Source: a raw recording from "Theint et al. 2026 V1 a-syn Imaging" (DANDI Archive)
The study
Lewy body dementias involve alpha-synuclein aggregates in cortical neurons and impaired visual perception. Thy1-jRGECO1a mice were injected in primary visual cortex (V1) with alpha-synuclein pre-formed fibrils, which seed aggregates, or with a control solution, and imaged awake through a cranial window over the following months.

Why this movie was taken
It is one of many recordings, collected to compare spontaneous and visually evoked activity over time; it was not chosen for what it shows. The mouse is awake, head-fixed, in front of a black screen, 5 months after injection; no visual stimulus is given. The file does not say which injection it had. Two-photon imaging of upper-layer V1. Left: fluorescence of jRGECO1a, a calcium indicator that brightens in neurons and their processes when they fire; it does not report aggregates. Right: same field, rise above each pixel's baseline (30th percentile of the clip), black 0% to white +68%; faint flickering grain is photon noise. Pixels 1.1 µm. 150 frames, 0.4 s apart (four raw frames averaged), 0 to 59.6 s, an excerpt of a longer recording. Frames were rigidly aligned; motion in depth remains, and bleaching is uncorrected. Contrast is set for this movie alone; the picture may be rotated or mirrored.

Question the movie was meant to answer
Which neurons and processes are spontaneously active without visual stimulation, how often, how strongly, and how much together?

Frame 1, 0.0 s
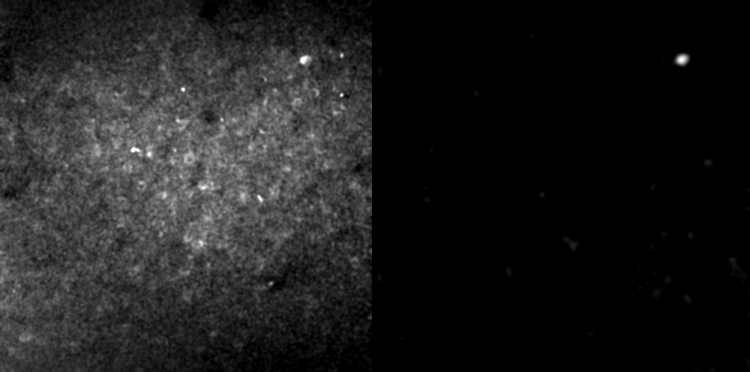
Pyramidal neurons in upper-layer V1 are mostly quiet as the clip opens, with one clear exception: a compact, roughly soma-sized structure already near the top of the scale, about two-thirds above its own baseline. It was probably caught during or just after a burst of spikes. When a neuron fires, voltage-gated channels admit calcium, which binds jRGECO1a and brightens it; pumps and buffers then clear the calcium. In V1 the signal's half-decay is about 0.1–0.2 s in Thy1-jRGECO1a lines under anaesthesia (PMC6181368) and 0.4 s after viral expression (PMC4846379), so a brief burst can fade within one or two frames here and single spikes may be missed.

Most of the resting fluorescence comes from neuropil, the dense mesh of dendrites and axons. A few cell bodies stand out as faint rings because the indicator is kept out of the nucleus, and dark gaps probably mark blood vessels. Several bright puncta show no matching rise, so they are bright at rest rather than firing; they may be indicator stored in lysosomes, as reported in these lines (PMC6181368), or lipofuscin, and cannot be read as alpha-synuclein aggregates.

With only a black screen in view, activity should arise mainly from recurrent cortical circuits, thalamic input and arousal or movement. Weak rises elsewhere are scattered and near the noise, so nothing yet suggests a population event. The next minute tests who fires, how often and whether together; the injection remains unknown.

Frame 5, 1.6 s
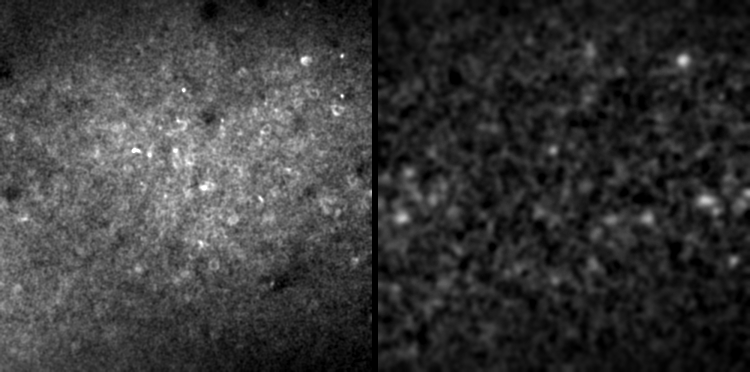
Upper-layer V1 appears to switch from sparse firing to a shared rise in activity, beginning between 0.8 and 1.2 s and growing by 1.6 s. jRGECO1a climbs modestly across most of the neuropil, with stronger, roughly soma-sized hot spots on both sides of the field, so some neurons probably fire well above the average. A broad neuropil rise would reflect many dendrites and axons taking up calcium together. A change in arousal or movement could drive it, as in other awake-mouse recordings, but behaviour is not shown.

The neuron active at the start dims by 0.4–0.8 s, consistent with calcium clearance, then brightens again with the population, so it probably fires again.

Tissue motion in depth is a real alternative: different cell-body rings come into view and at least one resting punctum fades. Part of the rise may therefore be a shifted focal plane; whether it decays like a calcium transient will help decide.

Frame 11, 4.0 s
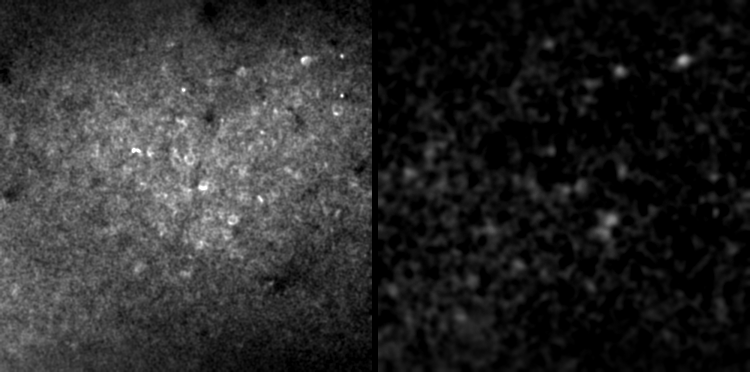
Individual neurons now fire in a staggered sequence while the shared neuropil rise subsides. At 2.0–2.4 s one soma on the right flank and another above the field's centre brighten strongly, and both have largely faded by 2.8 s, consistent with brief bursts followed by calcium clearance. A central neuron follows, bright at 2.4–2.8 s and dimming by 3.2 s; its elongated signal may include a proximal dendrite. An upper neuron, already moderately active from 2.0 s, peaks only at 3.2 s, so it probably fires a second burst. Its upper-right neighbour stays elevated throughout, suggesting repeated spiking. These cells overlap in time without peaking together, as loosely coupled recurrent activity would produce.

Neuropil jRGECO1a falls unevenly, rising again around 2.8–3.2 s before becoming low by 4.0 s, especially on the right. Cell-body rings and dark gaps also change, so depth motion probably still contributes. The broad rise remains weak evidence for a population event; the local, multi-frame somatic transients are more convincing.

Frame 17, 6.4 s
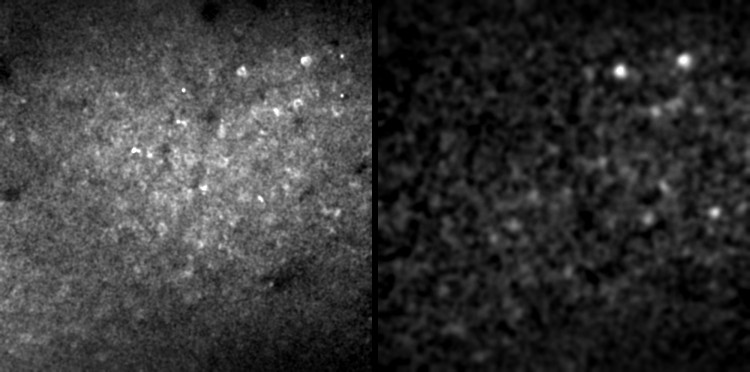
Upper-layer V1 falls to a quiet trough at 4.8 s, then recovers with a new, changing set of active neurons. The upper-right neuron is the main exception to the lull: its jRGECO1a signal dims from 4.4 to 5.2 s but stays above baseline, then climbs to a strong peak by 6.0–6.4 s, probably from renewed spiking. Its signal widens at 5.6–6.0 s while nearby resting puncta stay compact, so an adjacent cell or process may contribute.

A central neuron brightens at 5.2 s, and several scattered somata follow at 5.6 s as neuropil rises modestly; most of these fade by 6.0–6.4 s. The upper neuron, near baseline at 4.4–5.2 s, jumps at 6.4 s alongside its upper-right neighbour, suggesting shared input or chance overlap. A right-flank soma builds more gradually.

Partial co-activation is plausible, but rings appearing and vanishing within one frame could also reflect depth motion. The two upper neurons, which brighten repeatedly, are the firmest evidence for spontaneous firing.

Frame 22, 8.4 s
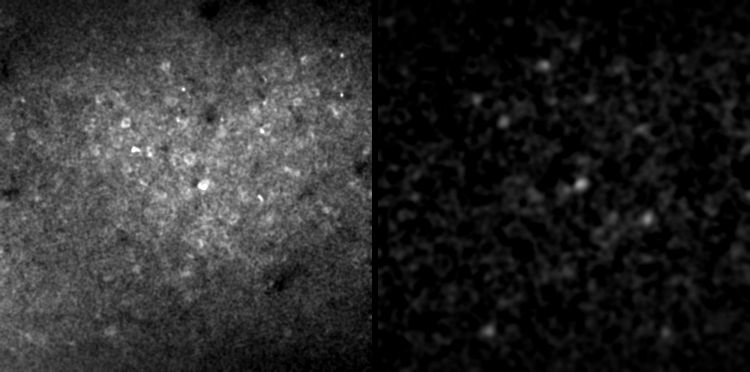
Activity passes from the upper neurons to a central one, and then the network quiets. The upper neuron peaks at 6.8 s, at least doubling its resting fluorescence, and fades steadily to near baseline by 8.4 s. That fall is slower than the indicator's own decay reported for these mouse lines, so spiking probably thinned out gradually. Its upper-right neighbour falls in steps, from near the top at 6.4 s to about half by 6.8 s and a third by 7.2–7.6 s, with a small rebound at 8.0 s, as tapering spiking would produce. Their joint peak at 6.4 s therefore looks more like brief overlap than sustained shared drive. The right-flank soma also peaks at 6.8 s, then wanes by 8.0 s.

The central neuron, beside a resting punctum, rises abruptly at 7.6 s, peaks at 8.0 s and is dimming at 8.4 s, consistent with a short burst. A soma below and to its right shines for essentially one frame at 7.2 s; jRGECO1a is fast enough for that to be one brief burst, although movement through focus cannot be excluded.

By 8.4 s neuropil jRGECO1a is low, and the set of cell-body rings in focus changes between 8.0 and 8.4 s, so a focal shift accompanies the lull.

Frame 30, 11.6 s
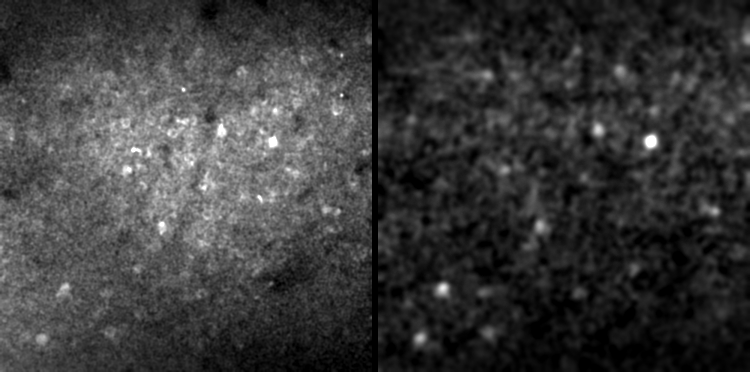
Upper-layer V1 emerges from a brief lull into a staggered build-up of firing. The central neuron's signal is down to about a third of its peak at 8.8 s, and little else is active. The neuron beside the dark vessel-like gap, already active at 2.4 and 5.6 s, then fires at 9.2 s and again at 10.4 s, each rise lasting about a frame. A right-edge soma rises at 9.6 s and is strong from 10.0 to 11.2 s, apart from a dip at 10.8 s, before falling at 11.6 s; an adjacent soma joins it clearly at 10.4 s, as does the upper neuron.

A neuron between that pair and the field's centre climbs from 9.6 s to a first peak at 10.4 s, dips at 10.8 s and holds the top of the scale at 11.2–11.6 s. A rise kept up for so long, in an indicator this fast, suggests sustained or repeated spiking. Two somata in the opposite lower corner light up later, one by 11.2 s and the other at 11.6 s.

Neuropil jRGECO1a rises with them, so shared drive such as arousal is plausible, although the somata do not peak together. Short sideways streaks at 11.2–11.6 s suggest tissue movement, so one-frame somatic signals remain uncertain.

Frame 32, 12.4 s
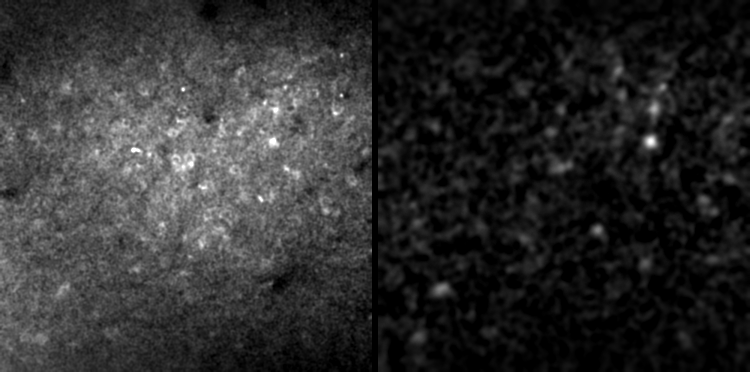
Upper-layer V1 comes down from its staggered build-up, and firing probably thins out across most active neurons. The neuron between the right-edge pair and the centre stays near the top of the scale at 12.0 s and is only slightly dimmed at 12.4 s. A signal held this long in a fast indicator points to continued spiking, not to slow clearance from one burst. The two lower-corner somata hold their jRGECO1a signal through 12.0 s, then fall together to weak or moderate levels by 12.4 s. Their shared timing could reflect common input ending, but small movement could dim both at once.

Two neurons nearer the centre, one across the vessel-like gap from the gap-side neuron and one below it, are bright at 11.6 s but mostly lost by 12.0 s. With half-decay times of 0.1–0.4 s reported in V1 (PMC6181368, PMC4846379), the end of a short burst is enough to explain this, and loss of focus is possible but not needed.

Neuropil signal also drops to near baseline, so the earlier broad rise was brief. A weak rise just above the brightest neuron persists, but it overlaps a bright resting spot.

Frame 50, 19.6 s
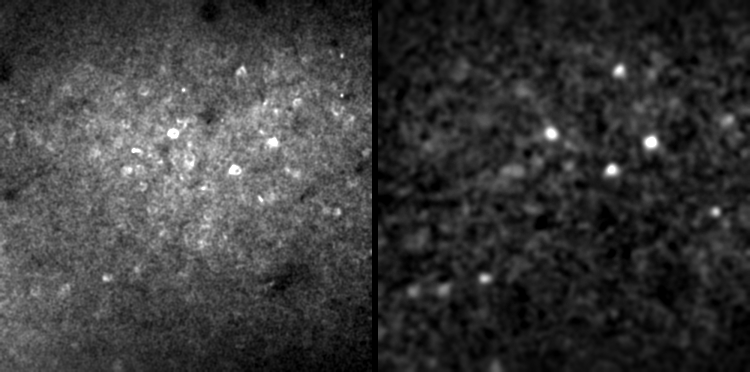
Upper-layer V1 alternates between sparse firing, two shared rises and its deepest shared dip so far. At 13.2 s a soma beside the upper neuron and two neighbouring somata below the gap-side neuron brighten together. The gap-side neuron then reaches the top of the scale almost alone at 14.4 s, and a soma near the upper-right edge is strongest at 16.0 s.

At 16.8 s neuropil jRGECO1a lifts with the gap-side neuron, one across the gap, the neuron that dominated at 11.6–12.4 s and lower-corner somata; the gap-side and dominant neurons are strong at 17.2 s. Within one frame the whole field falls, and at 18.0 s neuropil is about 16% below its median and the formerly active somata are at or below baseline. Resting puncta keep their brightness, so excitation light did not simply drop. A brief shared loss of input would produce this, though a small change of depth may contribute.

The dominant neuron fires again from 18.8 s, and at 19.6 s it is joined by the gap-side neuron, a third below the gap, the upper neuron, weaker lower-corner somata and raised neuropil. This partly repeats the 11.6 and 16.8 s groupings, as shared input or a recurring ensemble might produce. The overall set of cell-body rings changes little, which weakens a purely focal explanation. A right-flank soma is already bright at 18.4 s, so not every neuron follows this pattern.

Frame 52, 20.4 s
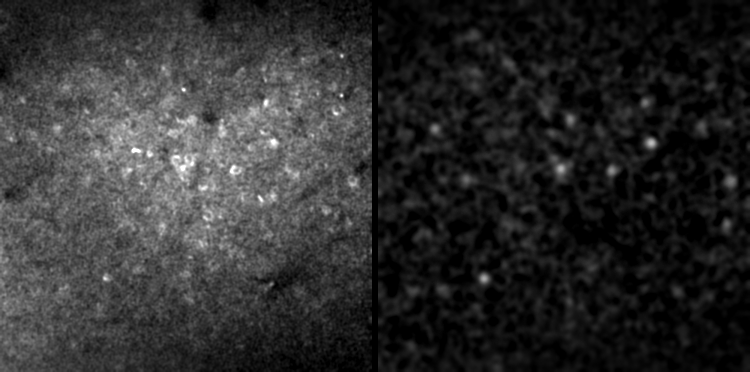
The shared rise of 19.6 s ends and upper-layer V1 returns toward sparse activity, with neurons dropping out at different rates. Neuropil jRGECO1a is already lower at 20.0 s. The dominant neuron stays near its peak at 20.0 s and is only partly dimmed at 20.4 s, while the one below the vessel-like gap declines over both frames. Such stepwise falls are expected when spiking thins out rather than stopping at once. The lower neuron's cell-body ring stays recognisable as it dims, so its rise was probably true firing, which weakens a purely focal explanation for this grouping.

Two others stop more abruptly. The top neuron is almost lost by 20.0 s, and the gap-side neuron stays strong until then but is weak at 20.4 s. jRGECO1a in these mouse lines decays fast enough for the end of a short burst to look like this, although central rings also sharpen at 20.4 s, so a small focal contribution remains possible.

A right-edge soma brightens only at 20.0 s and is halved by 20.4 s, consistent with one brief burst; a lower-left soma does much the same. Faint new central rises are uncertain.

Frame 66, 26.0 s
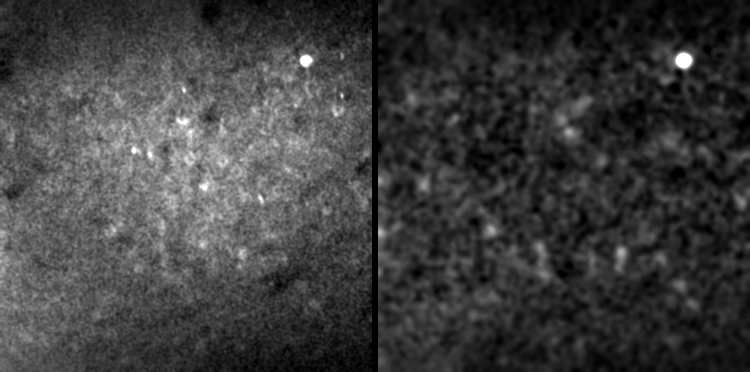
Upper-layer V1 fires sparsely until about 25 s, then one upper-right neuron, at the same site that was active from 0 to 8 s, fires very strongly. Before that, brief somatic rises move between sites. The dominant neuron finishes fading, the gap-side neuron rebounds at 21.2 s, and at 22.4–22.8 s a modest neuropil lift accompanies renewed firing of the dominant neuron, a strong right-flank soma and several others. Single somata peak at 23.6 and 25.2 s, as unsynchronised spiking would produce.

The upper-right soma is inconspicuous at 25.2 s, already bright at 25.6 s and at the top of the scale by 26.0 s, nearly double its baseline. This rise fits a high-frequency burst that loads calcium faster than the cell can clear it. The soma looks solid rather than ring-shaped, most simply because its signal is saturated.

Neuropil rises at 25.6–26.0 s to about 9% above its median, the highest level so far. Between those two frames the set of cell-body rings in focus changes, so the tissue probably moved in depth. The neuron had brightened before this shift, which argues that it fired and did not merely drift into view, though the shift may add to its apparent size.

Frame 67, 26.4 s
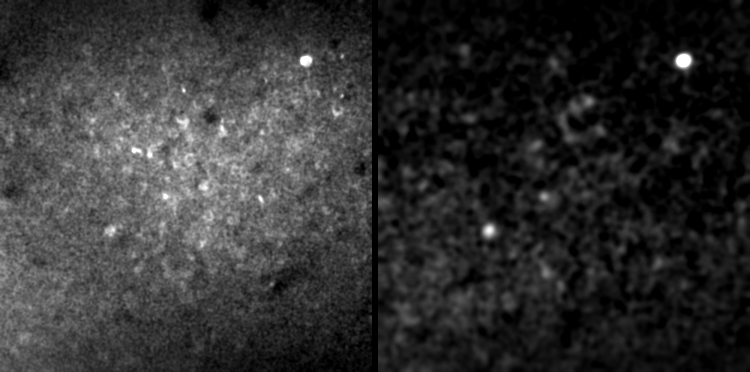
The upper-right neuron stays strongly loaded with calcium while a second neuron, in the lower left half of the field, becomes clearly active. The first remains at the top of the scale even as neuropil jRGECO1a falls. The focal plane that shifted by 26.0 s appears to stay put, since the same cell-body rings remain in view, so its persistence is better explained by continued calcium loading than by drift. Because the signal is saturated, continued spiking and early calcium clearance cannot be separated.

The lower-left soma was already rising at 26.0 s and is now near its peak, in the same place and with a visibly brighter cell body, so it probably fired a burst within this interval. It brightens as the neuropil dims, which argues against a broad population drive. A weaker compact rise nearer the centre coincides with a newly distinct bright spot, and the faint rim beside the vessel-like gap changes shape; both could be local motion.

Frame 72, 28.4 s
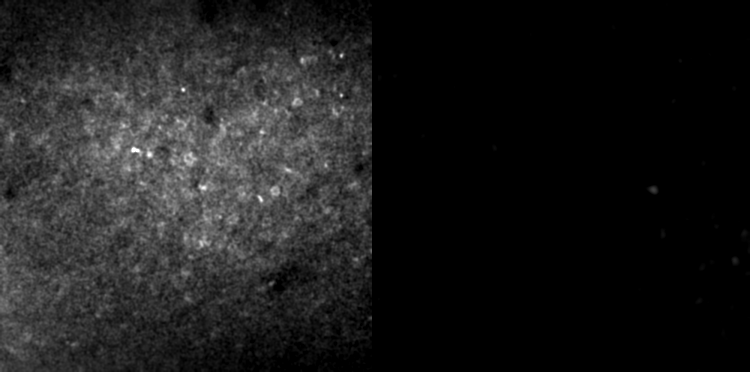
The upper-right neuron's strong transient runs down, making a true burst the better reading of its signal. Its jRGECO1a signal is leaving the top of the scale by 27.2 s, is down by about half at 27.6 s and weak at 28.0 s, and is gone at 28.4 s. This fall over more than a second is slower than the indicator's own decay, so spiking probably thinned out gradually. Late in the decay the signal looks elongated, so an adjoining cell or process may contribute.

The lower-left soma also declines, with a brief plateau or small rebound at 27.6 s. Several other somata show modest rises then as the neuropil lifts slightly, so weak shared input is possible. One below and right of centre goes on to peak at 28.0 s, probably a short burst, and is gone by 28.4 s. The set of cell-body rings in focus also changes over 28.0–28.4 s, so returning tissue may have helped remove it.

At 28.4 s nearly the whole field sits at or below baseline, with neuropil about 14% below its median. Resting puncta hold their brightness, which argues against a simple drop in excitation light. A brief shared fall in activity and the depth change occur together here, so the lull cannot be read as complete network silence.

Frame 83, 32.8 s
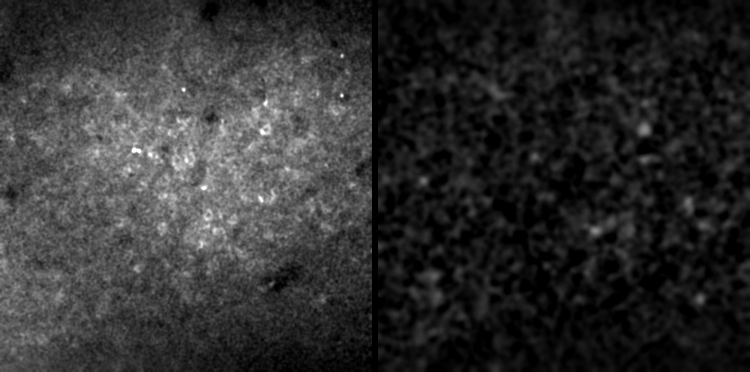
Upper-layer V1 leaves the lull with a brief run of staggered somatic firing, led by a neuron below and right of the field's centre. A right-flank soma is first, at 28.8 s. The leading soma is bright by 29.2 s and at the top of the scale at 30.0 s, consistent with repeated spiking. It dims sharply by 30.4 s while its cell-body ring stays visible, then is moderately bright again at 31.2 s. jRGECO1a is fast enough for so large a fall within one frame when a burst ends, and the persistent ring argues against the cell leaving focus; renewed spiking would explain the return.

A soma above and to its right is bright at 30.0 s, a right-edge soma follows at 30.4 s, and the gap-side and upper neurons at 31.2 s. This order suggests loose, not synchronous, co-activity.

At 32.0 s jRGECO1a drops almost field-wide, to about 11% below its median, and the cell-body ring seen on the right at 28.4 s stands out again. Bright resting puncta keep their brightness, so illumination did not simply fall. A shared fall in activity, accompanied by a small change of depth, would fit; the two cannot be cleanly separated. By 32.8 s neuropil has recovered and only modest somatic rises appear, at other sites.

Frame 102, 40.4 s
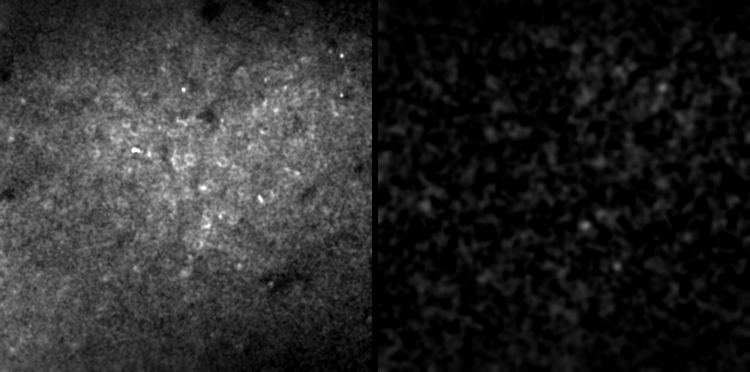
Upper-layer V1 passes through a modest lull and then a run of sparse firing in which the active neurons keep changing. At 34.0 s jRGECO1a is low almost everywhere, with neuropil about 4% below its median, yet a soma below centre is strong at 34.4 s. One upper-right soma, weakly raised at 34.0 s, is brighter at 35.2 s, but it overlaps a resting punctum that also swells, so a focal contribution is possible.

At 36.8 s the neuropil lifts modestly and two neighbouring somata beside the vessel-like gap light up with visible cell bodies, alongside two weaker neurons. Weak shared input could explain this. By 38.0 s the neuropil is low again, yet a compact source beside the gap and another soma near the upper left are strong, so these neurons fire without a broad rise. The central neuron beside its resting punctum follows at 38.8 s.

The upper neuron, one of the early repeat firers, then climbs from 38.8 s to the top of the scale at 39.2–39.6 s, joined at 39.6 s by a soma above the gap-side neuron. A right-flank soma stays raised from 38.0 to 39.2 s, suggesting repeated spiking.

By 40.4 s only faint somatic rises remain, consistent with brief, loosely coordinated bursts.

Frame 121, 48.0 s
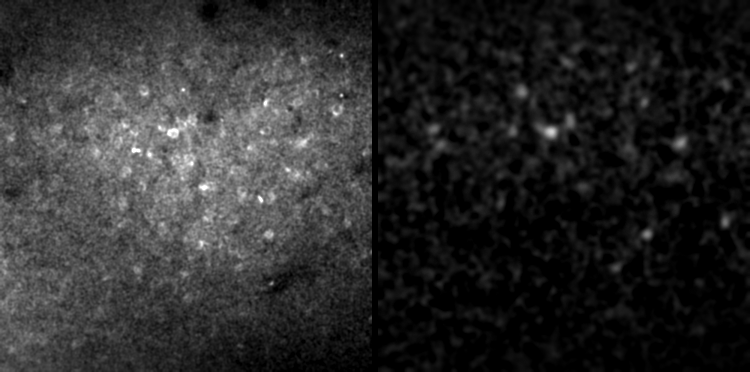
Upper-layer V1 alternates between two brief, modest shared rises and a stretch of sparse firing. At 41.6 s neuropil jRGECO1a lifts slightly while the gap-side neuron and another left of and below centre brighten strongly, as weak common input might produce. Both are gone by 42.8 s. Isolated bursts then appear one after another: the neuron below the gap at 43.6 s, a right-flank soma at 44.0 s and the gap-side neuron again at 45.2 s, when the neuropil also lifts for a single frame.

At 46.8 s the neuropil rises again, but with different leaders: the upper neuron, two somata on the left and a pair below centre, plus a diffuse patch to the right that may be dendrites or out-of-focus cells. By 48.0 s these have mostly faded and the gap-side neuron is strong again, so it clearly fires repeatedly. A right-flank soma spans both moments, as sustained spiking would allow.

Depth motion still matters: a lower-right soma, body included, is visible at 45.6 and 48.0 s but missing at 46.8 s. Changing participants may therefore partly reflect changing focus rather than different ensembles.

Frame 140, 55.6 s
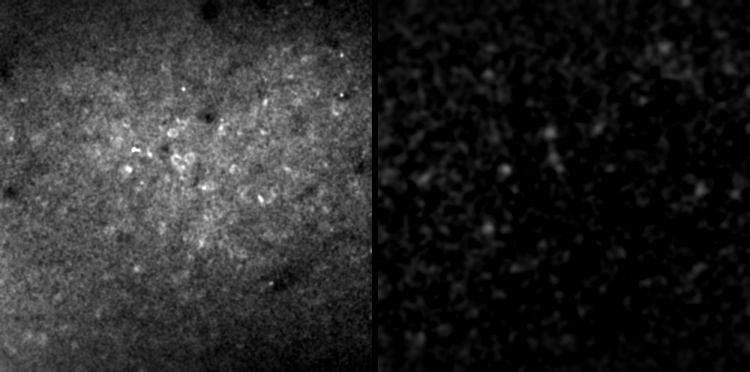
The gap-side neuron, already active at 48.0 s, fires its longest burst of the clip so far, holding the top of the scale from 48.4 to 49.2 s. Its soma is ring-shaped at 48.0 and again at 49.6 s, so it looks filled between only because the display saturates. Holding the signal for three frames in a fast indicator suggests sustained spiking. Neuropil, a soma on the left and a few on the right rise with it, as weak shared input might produce. The signal then falls stepwise and is gone by 50.4 s, as calcium clearance after tapering spikes would give, though its body is hard to find there.

Firing then becomes sparse, and at 52.4 and 53.2–53.6 s almost the whole field dips to or below baseline. Cell-body rings and resting puncta remain clear, so the tissue has not simply blurred; a small focal shift may still deepen these lulls.

The gap-side neuron returns at 54.0 s. At 54.4 s its neighbour just below peaks with a third soma to the right, and at 54.8 s the gap-side neuron is back at the top of the scale while the neighbour has dimmed. The neighbour's ring was visible during the lull and stays recognisable afterwards, favouring a true burst. By 55.6 s both are weak, leaving an elongated signal that may include a process or adjacent cell.

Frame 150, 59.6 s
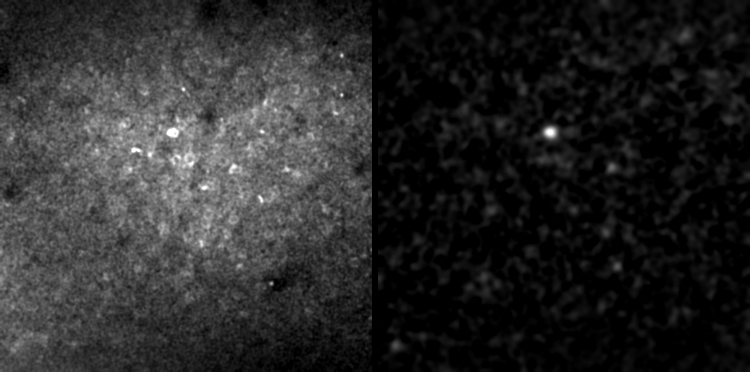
Upper-layer V1 passes through one more brief, modest shared rise and ends with the gap-side neuron firing strongly almost alone. After a quiet phase at 56.4–56.8 s, jRGECO1a lifts across the neuropil at 57.6 s, along with somata in the lower-left corner, on the right flank and near the upper-right edge. By 58.4 s the broad signal has gone but the lower-left soma remains moderately raised, as calcium clearing after a burst would appear. The right-flank rise overlaps a resting punctum, so focal motion may contribute there.

At 58.8 s the gap-side neuron and its neighbour below brighten together, repeating their 54.4 s pairing and suggesting shared input or local coupling. By 59.6 s the gap-side soma is at the top of the scale while its neighbour has faded with its ring still visible, so their firing diverges. The clip ends before this burst decays.

Overall, spontaneous activity is sparse and loosely coordinated, with a few repeat firers; depth motion makes firing rates and the extent of co-activity uncertain, and nothing here identifies the injection.

